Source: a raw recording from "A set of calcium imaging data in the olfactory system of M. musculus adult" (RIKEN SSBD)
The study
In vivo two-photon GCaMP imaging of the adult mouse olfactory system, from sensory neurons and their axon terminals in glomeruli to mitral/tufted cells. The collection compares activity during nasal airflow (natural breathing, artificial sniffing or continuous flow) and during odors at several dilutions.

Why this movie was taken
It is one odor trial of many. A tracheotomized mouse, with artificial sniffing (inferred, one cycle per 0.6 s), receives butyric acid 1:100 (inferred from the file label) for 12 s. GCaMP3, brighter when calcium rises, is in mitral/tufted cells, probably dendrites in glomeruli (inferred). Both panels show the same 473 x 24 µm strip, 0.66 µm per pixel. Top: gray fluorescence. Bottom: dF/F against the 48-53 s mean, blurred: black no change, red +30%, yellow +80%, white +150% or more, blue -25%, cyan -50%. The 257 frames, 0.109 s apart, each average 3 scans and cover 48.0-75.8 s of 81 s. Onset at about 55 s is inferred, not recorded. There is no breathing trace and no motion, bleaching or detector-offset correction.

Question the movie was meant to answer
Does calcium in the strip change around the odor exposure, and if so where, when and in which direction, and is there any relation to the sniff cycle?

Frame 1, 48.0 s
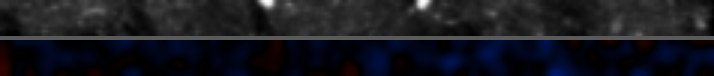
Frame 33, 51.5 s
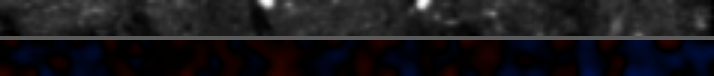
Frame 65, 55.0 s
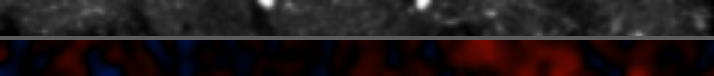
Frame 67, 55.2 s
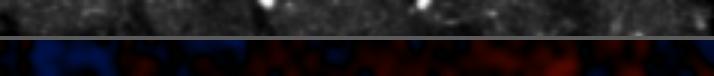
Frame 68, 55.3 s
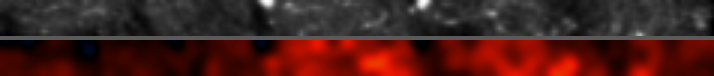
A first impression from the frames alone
Sniff modulation changes in opposite directions after odor in neighbouring glomeruli. Frames and notes: before odor, tufts before the first spot follow the 0.6 s rhythm by only 2-3%, whereas the two airflow-responsive territories swing by about 8%. After odor the first shows sniff-timed swings of roughly 5-10% or more (for example 6 to 14% to 5% near 74.5-75.0 s), while the airflow-responsive pair shrink to 3-4%. A uniform gain, bleaching or focus change cannot enlarge one and shrink the others. Inference: either odor lingers selectively at one receptor type, or odor re-weights airflow drive between glomeruli for many seconds. The raised mean could also enlarge the swings through GCaMP nonlinearity.

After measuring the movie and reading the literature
Sniff rhythm after odor: one glomerulus up, others down
In all four repeats from one imaged strip of mouse olfactory bulb, one patch pulses more strongly with each artificial sniff for several seconds after a 12-second odor, while its odor response fades, and four other patches pulse less than before the odor; the cause is untested.

What is missing comes first: no blank trial, airflow trace or image of the sensory terminals was available, so causes here are inferred. All counts are from one field and one odor.

Before odor, the five territories pulse with the artificial sniff at about 1.66 Hz. The left end (A) and the territory beyond the second spot (D) pulse by 7-10%; the one before the first spot (B) by 2.3-2.8%. After odor, B pulses by 4.8-6.6% and A, C, D and E all pulse less: A by about 75%, C and D by 60%, E by 45-50%. These signs hold in 4 of 4 trials, and the rising columns match B's outline, with two small strips near bright spots. Slow bouts do not explain B. Measured against A's phase, B's gain is greatest just after odor, 6.6-11.0%, and down to 3.1-4.5% by 73-76 s.

Could processing have made this? Averaging three scans attenuates the rhythm equally before and after, by about 5%. The common colour scale and baseline cannot give opposite signs, and the gray panel agrees in sign when divided by current fluorescence. The excerpt ends at 75.8 s, so full recovery is not seen. Lateral motion is negligible; local axial drift in A cannot be excluded.

For B the plainer of the reader's alternatives fits better. B's odor response decays with a time constant of 4-6 s and its pulsing shrinks with it. Pulse per elevation after odor resembles that late in odor. But the ratio is lower early in odor and scattered afterwards, two trials have intercepts above the pre-odor pulse, and B's pulse already grows with spontaneous level before odor. A sniff-paced odor tail is likely, about 65%; raised airflow gain or level-dependent gain is not excluded.

The decline elsewhere is the more interesting part. A and D also fall below baseline, and recover partly within seconds in 4 of 4 trials; C and E do not. Pre-odor pulsing is alike in all trials, against bleaching. Adaptation or inhibition would do this. A and D are weakest right at offset, which a brief drop in airflow could also produce, though B still pulses by 6-16% then.

The nearest opened paper, PMC13066794, reports glomerulus-specific post-odor suppression and afterimages in mouse mitral/tufted dendrites; prolonged odor is known to habituate glomeruli (PMC4585128). What is left is the change in the sniff-paced swing itself. The likely source paper could not be read, so this may already be plotted there.

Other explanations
Airflow gain truly raised in B: not required, not excluded (intercepts above pre in trials 11 and 12). About 15%.
Level-dependent gain or GCaMP nonlinearity in B: not excluded. Before odor, two-cycle swing already rises with spontaneous level in B (slope 0.39, r 0.48, n = 20) and E (0.31, r 0.48, n = 20), over a range of only -2 to +2% in B. Against it as a general effect: C at +7 to +9% in early decay swings 1.0-2.6%, a brief test at lower elevation. About 20%.
Slow bouts leaking into the sniff band: rejected, 4 of 4.
Motion: at most 0.03 um sniff-locked lateral shift. Focus: A's image contrast falls 13-17% after odor in 4 of 4, B's rises 8-12%, others change -1 to -9% and +5 to -... is small (C +5% in trial 15), mean-image correlation 0.93-0.95. This may be activity; local axial drift in A cannot be ruled out, but the swing loss there is about 75%.
Bleaching: pre-odor swings are alike across trials, so the loss resets. Order and interval of trials are not recorded; trial 14 was not available.
Airflow reduced at valve closure: about 20%. A and D are smallest at offset (67.9-69.1 s: 0.3-3.1% and 0.2-2.7%) and then rise, which fits a transient flow interruption as well as inhibition. Against a full stop: B still swings 6-16% then. A-D phase is unchanged (-21, -22 deg).
Pre-odor rhythm partly ambient or residual odor, making the loss plain habituation: not excluded.

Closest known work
Nearest: PMC13066794 (opened in passages). Mouse mitral/tufted dendritic GCaMP6f: ON-responding glomeruli are suppressed after odor, others activated, with persistent inverted afterimages. Same: glomerulus-specific, seconds-long post-odor changes of both signs. Differs: the passages read concern response level, not sniff-paced swing. Left as new: the sniff-paced swing itself falls in four territories while one odor-responding territory keeps a sniff-paced tail.
PMC4585128 (opened in passages): 30 s odor reduces later glomerular responses for minutes, attributed to sensory-neuron adaptation. Differs: tested with odor pulses, not airflow rhythm.
PMC7378796 (opened in passages): sniff-locking of sensory and mitral/tufted cells; no post-odor comparison in the passages seen.
PMC13116878 (opened in passages): airflow shapes basal glomerular activity; no seconds-scale post-odor test seen.
PMC6397952 (opened in passages): history-dependent concentration-change responses between sniffs.
PMC3610170 (abstract only): sniff-timed mitral/tufted calcium.

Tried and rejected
First territory boundaries were wrong (not rescaled; E empty) and were discarded. Phase did not discriminate odor from airflow drive in B: B lags A by 0, 6 and 7 deg before, during and after. B-D coherence fell from 0.77 to 0.65 after odor and B-A from 0.83 to 0.56, so B is less tightly locked after odor although larger. The claim that B's swing is proportional to elevation was weakened by a check. The claim of general recovery was withdrawn for C and E. The peak near column 137 by a bright spot was not interpreted. Ten searches found no report of post-odor loss of the airflow-paced swing.

